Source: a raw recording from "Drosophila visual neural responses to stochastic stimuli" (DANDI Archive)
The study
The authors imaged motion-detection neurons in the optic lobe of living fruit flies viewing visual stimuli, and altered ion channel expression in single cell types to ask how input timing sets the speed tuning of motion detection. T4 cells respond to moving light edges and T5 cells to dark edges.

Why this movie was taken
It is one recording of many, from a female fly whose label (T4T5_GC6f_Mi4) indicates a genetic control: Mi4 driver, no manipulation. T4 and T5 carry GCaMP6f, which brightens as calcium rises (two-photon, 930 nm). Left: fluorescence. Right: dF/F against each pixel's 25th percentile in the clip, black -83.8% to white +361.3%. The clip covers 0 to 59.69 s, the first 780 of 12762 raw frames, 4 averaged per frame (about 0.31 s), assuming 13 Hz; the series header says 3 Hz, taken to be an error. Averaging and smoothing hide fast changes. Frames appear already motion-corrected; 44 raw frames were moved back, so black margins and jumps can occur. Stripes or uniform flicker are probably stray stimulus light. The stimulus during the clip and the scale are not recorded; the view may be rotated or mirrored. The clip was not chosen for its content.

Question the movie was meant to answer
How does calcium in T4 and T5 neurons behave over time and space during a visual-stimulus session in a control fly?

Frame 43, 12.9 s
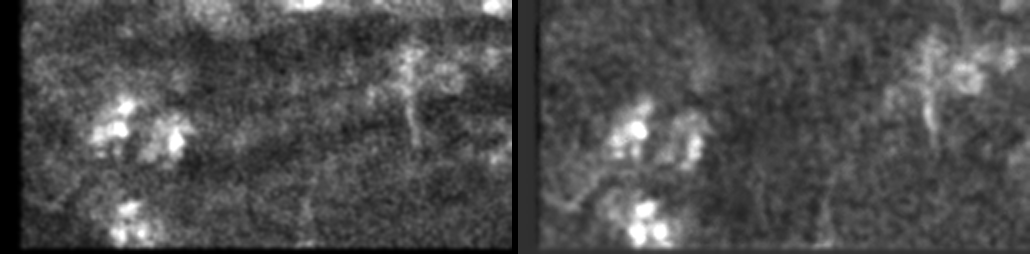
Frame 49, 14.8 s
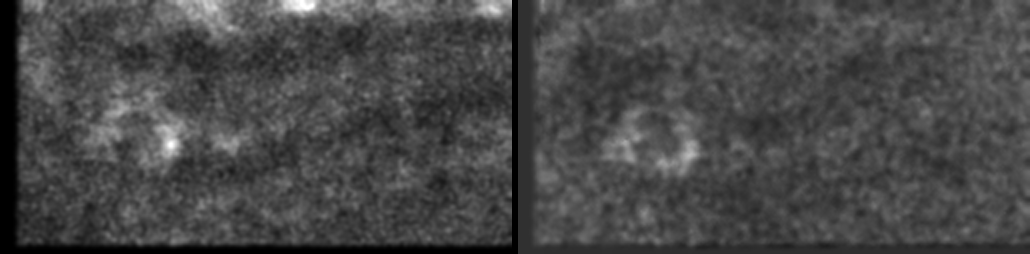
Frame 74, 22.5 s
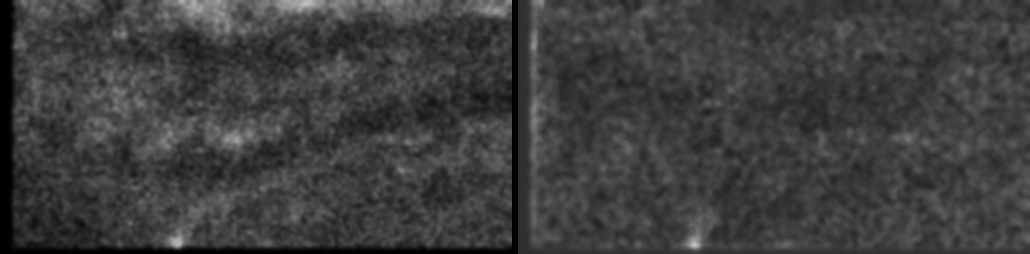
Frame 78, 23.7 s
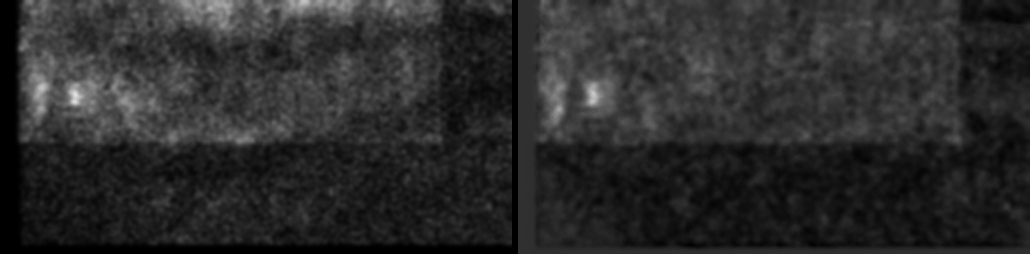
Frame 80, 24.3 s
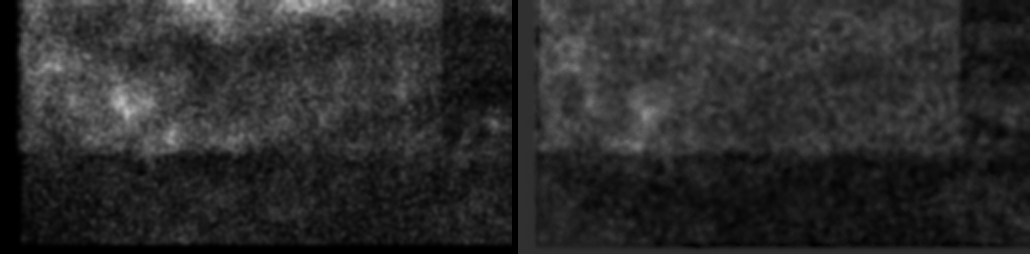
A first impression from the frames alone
Same terminals are recruited in one order in the first light cycle and in the opposite order in the second. Frames: the first group leads the ring at 12.6-13.5 s, and end pair, fork and horseshoe follow in turn at 23.4-24.6 s. Later the ring leads cluster and hook at 35.4-37.2 s, and the ring site leads the end cluster at 47.1-49.2 s. Established: T4/T5 axons are retinotopic and direction-tuned, so one layer should favour one order. Inference: edges probably cross the same receptive fields both ways, and either axons with opposite preferences overlap here or single terminals are incompletely selective. A population relay in both directions within one apparent layer of a control fly needs explaining.

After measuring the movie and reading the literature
Calcium waves reverse order between two sweeps
In one fly, two patches of motion-detector cells lit up in one order and, about 23 seconds later, in the opposite order; four of five other flies show a similar reversal at the same times, so a shared visual edge probably crossed their view first one way and then another, though what was shown was not stored.

What could not be tested comes first: there is no stimulus log, no unaveraged frames and no outline of single terminals. Cause and mechanism are inferred.

What is seen: in the first bright phase the cluster peaks at frame 43 and the ring at 44-45; in the second, the ring peaks at 116-117, the cluster at 118 and the end hook at 121-122. That is one pass in each order. The ring and cluster are the same structures in both passes (r 0.91 and 0.89 against a null 95th percentile of about 0.65). The third site, at the extreme end, is not (r 0.16), so 'same terminals' holds at patch level for 2 of 3 sites. The dark phases agree by eye and by ROI peaks (77-83, then 155-160), but the block test there has only 6 blocks and the opposite sign (+0.28).

The light-phase reversal recurs in 4 of 5 other movies (rho -0.76 to -0.89), three of them controls and one a manipulated fly. The fifth moved too much. Dark reversal recurs in 2 of 5. Shared timing of background and responses points to one stimulus sequence. Edges sweeping one way and then back is the simplest reading, and the first reader offered it. The background ramp could not confirm it, and some activity does not fit one clean wave: mid-band peaks at 31-35 and an outward run in the lower band.

Why one band carries both orders: neighbouring bands of opposite preference are plain in 15983107 and 15983425, as in the published layers, front-to-back beside back-to-front, selectivity about 0.8 (PMC5582866). The band need not be a single layer. Other sites in this fly are strongly selective (up to 0.8-0.9).

Against this, ring and cluster are nearly unselective (about 0.15 and -0.03), their low-index blobs (255, 211 px) exceed the largest in four other movies (103 px), and no displacement between sweeps was resolved. Overlap in depth, dendrites, off-axis tuning or weakly tuned terminals all remain.

Could processing have produced it? Averaging four frames to 0.31 s limits order to about one frame for cluster and ring in light 1. Part-blanked frames 39-40 and 78-80 weaken the end-zone timing, and before masking the main-movie correlation was -0.07. Light-phase ring and cluster peaks fall on unblanked frames. Only the first minute was seen, and optical sectioning can mix sheets within a pixel.

The source paper could not be opened. Nothing clearly new remains beyond two unexplained patches in one fly.

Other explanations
Rivals for the shared sites:
1. Single terminals that are incompletely selective (about 10%). For: same pixel pattern in both sweeps (r 0.89-0.91), near-equal amplitude. Against: other sites in this fly reach 0.7-0.9, and published pixels average about 0.8. Untested at single-terminal level.
2. Dendritic regions where all subtypes overlap (about 15%). For: equal response to both sweeps. Against: the ring answers light and dark (r 0.74-0.84), whereas T4 or T5 dendrites alone should favour one polarity. Anatomy not settled.
3. Cells tuned to an orthogonal or diagonal axis, answering both sweeps (about 10%). Against: amplitude among the largest in the field.
Rivals for the reversal itself:
4. Edges of different but not opposite directions, crossing this section in reverse order (about 12%). For: outward run of the far-right lower band in light 2; mid-band peaks before the end zone in light 1.
5. Motion, registration or averaging artefact (under 3% for ring and cluster). Against: unblanked frames, zero-shift match, four other flies. The end-zone timing could be affected.
6. Spontaneous wave (under 2%). Against: shared times across flies.

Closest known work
Nearest: PMC5582866 (opened). T4/T5 project to four lobula plate layers, layer 1 front-to-back and layer 2 back-to-front; per-pixel selectivity about 0.8 for gratings and ON/OFF edges. Same: zones of opposite preference. Differs: ring and cluster are near zero here.
PMC8769539 (opened): GCaMP6f in T4/T5 terminals, ON and OFF edges in several directions, retinotopic organisation, subtypes covering overlapping visual space. Same: retinotopy and overlap. Differs: onset order in two sweeps is not in the passages read.
PMC5047565 (opened): lobula plate regions selective and non-selective for diagonal motion. Differs: diagonal versus cardinal, not opposite.
PMC5737883 (opened): direction-tuned T4/T5 dendrite calcium; relevant to the dendrite rival.
PMC13211874 (opened): no match in the passages read.
Left as new: at most the two compact low-selectivity patches in one fly, unexplained.

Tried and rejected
Time reversal of the background light: same and reversed direction fitted equally (0.56 each in the mean), no evidence either way.
Pixelwise main-movie correlation before masking: rho -0.07, with false peaks at part-blanked frames 39 and 79; replaced by the masked block test. Windows and threshold were also adjusted between these two calls, and windows were set after seeing the main movie.
First registration run failed on a software argument.
Motion artefact and spontaneous wave disfavoured by pattern match and shared timing.
Depth or sheet shift between light sweeps at ring and cluster: not found, under 2 px.

